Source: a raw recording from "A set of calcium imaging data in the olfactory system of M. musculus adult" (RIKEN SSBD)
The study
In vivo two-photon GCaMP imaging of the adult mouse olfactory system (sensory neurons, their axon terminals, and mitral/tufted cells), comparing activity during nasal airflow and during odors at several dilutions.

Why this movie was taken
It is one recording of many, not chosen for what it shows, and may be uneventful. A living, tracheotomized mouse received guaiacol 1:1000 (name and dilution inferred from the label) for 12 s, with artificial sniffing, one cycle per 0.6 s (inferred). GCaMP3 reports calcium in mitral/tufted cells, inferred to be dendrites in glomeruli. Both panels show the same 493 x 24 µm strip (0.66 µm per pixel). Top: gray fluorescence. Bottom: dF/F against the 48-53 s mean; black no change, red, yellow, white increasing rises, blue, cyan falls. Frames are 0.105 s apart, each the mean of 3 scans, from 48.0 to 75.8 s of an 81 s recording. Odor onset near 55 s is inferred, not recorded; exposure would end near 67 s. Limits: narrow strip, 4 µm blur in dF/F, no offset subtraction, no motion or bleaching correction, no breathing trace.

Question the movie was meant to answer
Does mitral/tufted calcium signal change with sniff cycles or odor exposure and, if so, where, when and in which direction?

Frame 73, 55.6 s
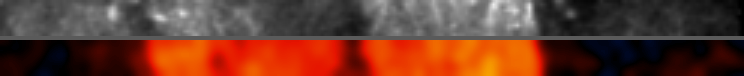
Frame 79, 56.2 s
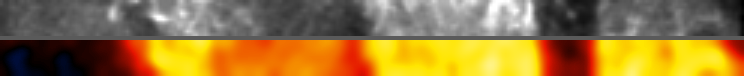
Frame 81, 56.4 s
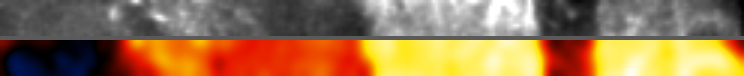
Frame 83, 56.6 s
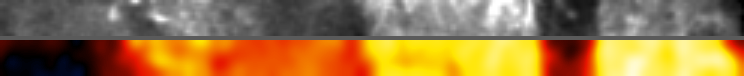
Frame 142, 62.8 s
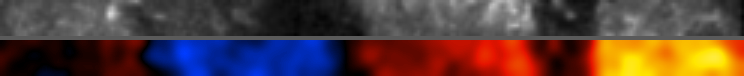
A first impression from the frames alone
One guaiacol-excited glomerular zone turns to deep suppression within 3 s, loses its airflow rhythm, and stays suppressed about 8 s after the odor. Seen: the zone surges with its bright neighbour at 55.6 s, crosses its pre-odor mean near 58.2 s, and settles about 14% below it with almost no sniff ripple. Pre-odor troughs averaged about 11% below. Its border is sharp, and adjacent groups stay excited. Inference: the loss of ripple suggests that the airflow drive itself is removed, which adaptation or depolarization block of the sensory neurons, or strong sustained inhibition, could cause. A sharp change of sign within one odor pulse is a stronger observation than plain adaptation.

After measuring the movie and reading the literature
Odor-excited zone flips rhythm, then falls silent
In 4 of 4 trials from one field, a zone of the mouse olfactory bulb was excited by guaiacol, fell below its resting level within about 2.5 to 4 seconds, kept a faint sniff-locked rhythm turned upside down while the odor lasted, and lost even that for about 3 to 6 seconds after the odor ended; the cause was not tested.

Untested first: this rests on one zone, one odor and one dose. No sensory-terminal signal, blank trial, dose series or inhibitory block was available, so the cause is inferred.

Mitral and tufted cells here follow each artificial sniff in clean air. Before odor the central zone ripples by about 10.6% every 0.598 s, nearly in step with its right neighbour R1. Guaiacol makes it surge to +78%; it then crosses its mean about 2.5 s after onset and settles near -14% during odor and -17% after it, below pre-odor troughs at -11%. The surge and the fall below baseline occur in 4 of 4 trials, crossing at 2.5-4.25 s. The dim half follows the bright half closely.

One part of the first reading needs correcting. During odor the rhythm is not lost: it shrinks and turns over in 4 of 4 trials, by 169-194 degrees, and correlation with R1 changes from about +0.8 or more to -0.76 or below. The residue has the zone's own spatial profile and is least at the border, although it also correlates with the left zone, so diffuse light is disfavored but not fully excluded. After the inferred odor offset it falls to noise in the bright half in 4 of 4; in the dim half 0.5-0.7% remains in 3 of 4. The clean-air rhythm then re-emerges near its original phase, close to full size in 1 of 4 before the excerpt ends.

The best reading, at about even odds, is failing sensory drive: adaptation or spike failure, with weak odor excitation persisting until odor clears. The zone darkens further at offset in 4 of 4 while the left zone brightens, as expected from loss of excitation. Against a clean argument, R1 rebounds in only 3 of 4 and R2 stays somewhat elevated, so inhibition, especially slow inhibition within the glomerulus, remains a serious rival. Trial 21 was affected later and more briefly than 23-25, but those three are not ordered, so accumulation over repeats is not established.

Averaging three scans leaves 5.7 samples per sniff and would not invert the rhythm; detector offset makes absolute dF/F sizes uncertain. Motion, saturation and duplicated frames do not explain the result.

PMC8059884, the nearest paper opened, has suppressive and mixed responses, weaker sniff coupling at high dose, and suppression matched by reduced glutamate. What is left is the inverted residue and its loss after odor, which I did not find in passages read. The likely source paper could not be opened, and may already show it.

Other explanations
1. Sustained intraglomerular or lateral inhibition (about 30%). For: strongly excited neighbours; R1's fall at offset in trial 21 and R2's lingering elevation weaken the release argument; suppression persists under GABA-B block in other work. Against: suppression deepens at offset in 4 of 4.
2. Mitral/tufted-intrinsic afterhyperpolarization or block (about 12%). For: follows a large calcium rise. Against: R1 and R2 reach larger rises in three trials and do not fall silent.
3. Receptor-level inhibition by guaiacol (about 3%). Against: first response is strong excitation.
4. Motion, bleaching, hemodynamics or processing (about 3%). Frames average 3 scans (0.105 s), giving 5.7 samples per 0.598-s cycle, so averaging does not create the sniff-frequency inversion; a smooth surge-decay simulation leaks under 0.2%. A sniff-locked axial movement would scale with brightness and could copy C's profile, but should persist after odor, when Ca's ripple vanishes. Slow GCaMP3 decay can delay and shrink changes but not invert a steady ripple alone. Detector offset makes true dF/F size uncertain. Only a 24-um strip in one plane is seen, and the excerpt cuts off recovery. No calcium-insensitive control exists.
5. Optical spill from the left zone. For: the residue correlates with that zone (+0.65 to +0.84) and is within about 20-55 deg of its phase. Against: profile is C's own, with a minimum between them, and the residue vanishes in Ca while the left ripple persists. Disfavored; diffuse out-of-focus odor-locked light is not fully excluded.

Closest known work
Nearest opened: PMC8059884. Same: glomerular responses with excitatory and suppressive components (26/748 pairs, 3.5%, glutamate), more adaptation and less inhalation coupling at high dose, M/T suppression mirrored in glutamate input and attributed to OSN adaptation, receptor inhibition or external tufted inhibition. Left as new: the inverted residual sniff rhythm below baseline and its loss after odor; not described in the passages read.
PMC4585128 (opened): 30-s odor habituates glomeruli for minutes through the periphery; tests later pulses, not resting airflow rhythm.
PMC7378796 (opened): sniff locking and odor-evoked phase advance in mitral cells during excitation.
PMC13116878 (opened): airflow-evoked basal glomerular activity, inhibited glomeruli.
PMC11908152 (opened): non-monotonic dose responses, attributed to inhibition (favours rival 1).
PMC6045664 (opened): transduction depolarization may inactivate sodium channels in sensory neurons.
PMC8578712 (opened): M/T suppression persists under GABA-B block.
PMC6597857 (opened): inhalation-linked suppression in mitral/tufted cells.
PMC6666444, Lecoq 2009, 'Peripheral adaptation codes for high odor concentration in glomeruli': tried, not in the open collection; closest by title.

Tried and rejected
Left-zone spill as source of the inverted ripple (disfavored). Fit leakage from the falling surge (under 0.2%). Broad-band noise (off-frequency null for Ca). Accumulation across trials: not supported as an ordered trend, only trial 21 differs. Full silence of the whole zone: not supported for Cb in 3 of 4 trials. Motion: static-structure registration stable apart from a failed fit in trial 21 during the surge; the dark-gap registration moved 1-2 px horizontally during odor, probably because bright neighbours alter the patch, so it cannot certify stability there. The first registration script failed. No absolute sniff phase: no breathing trace.

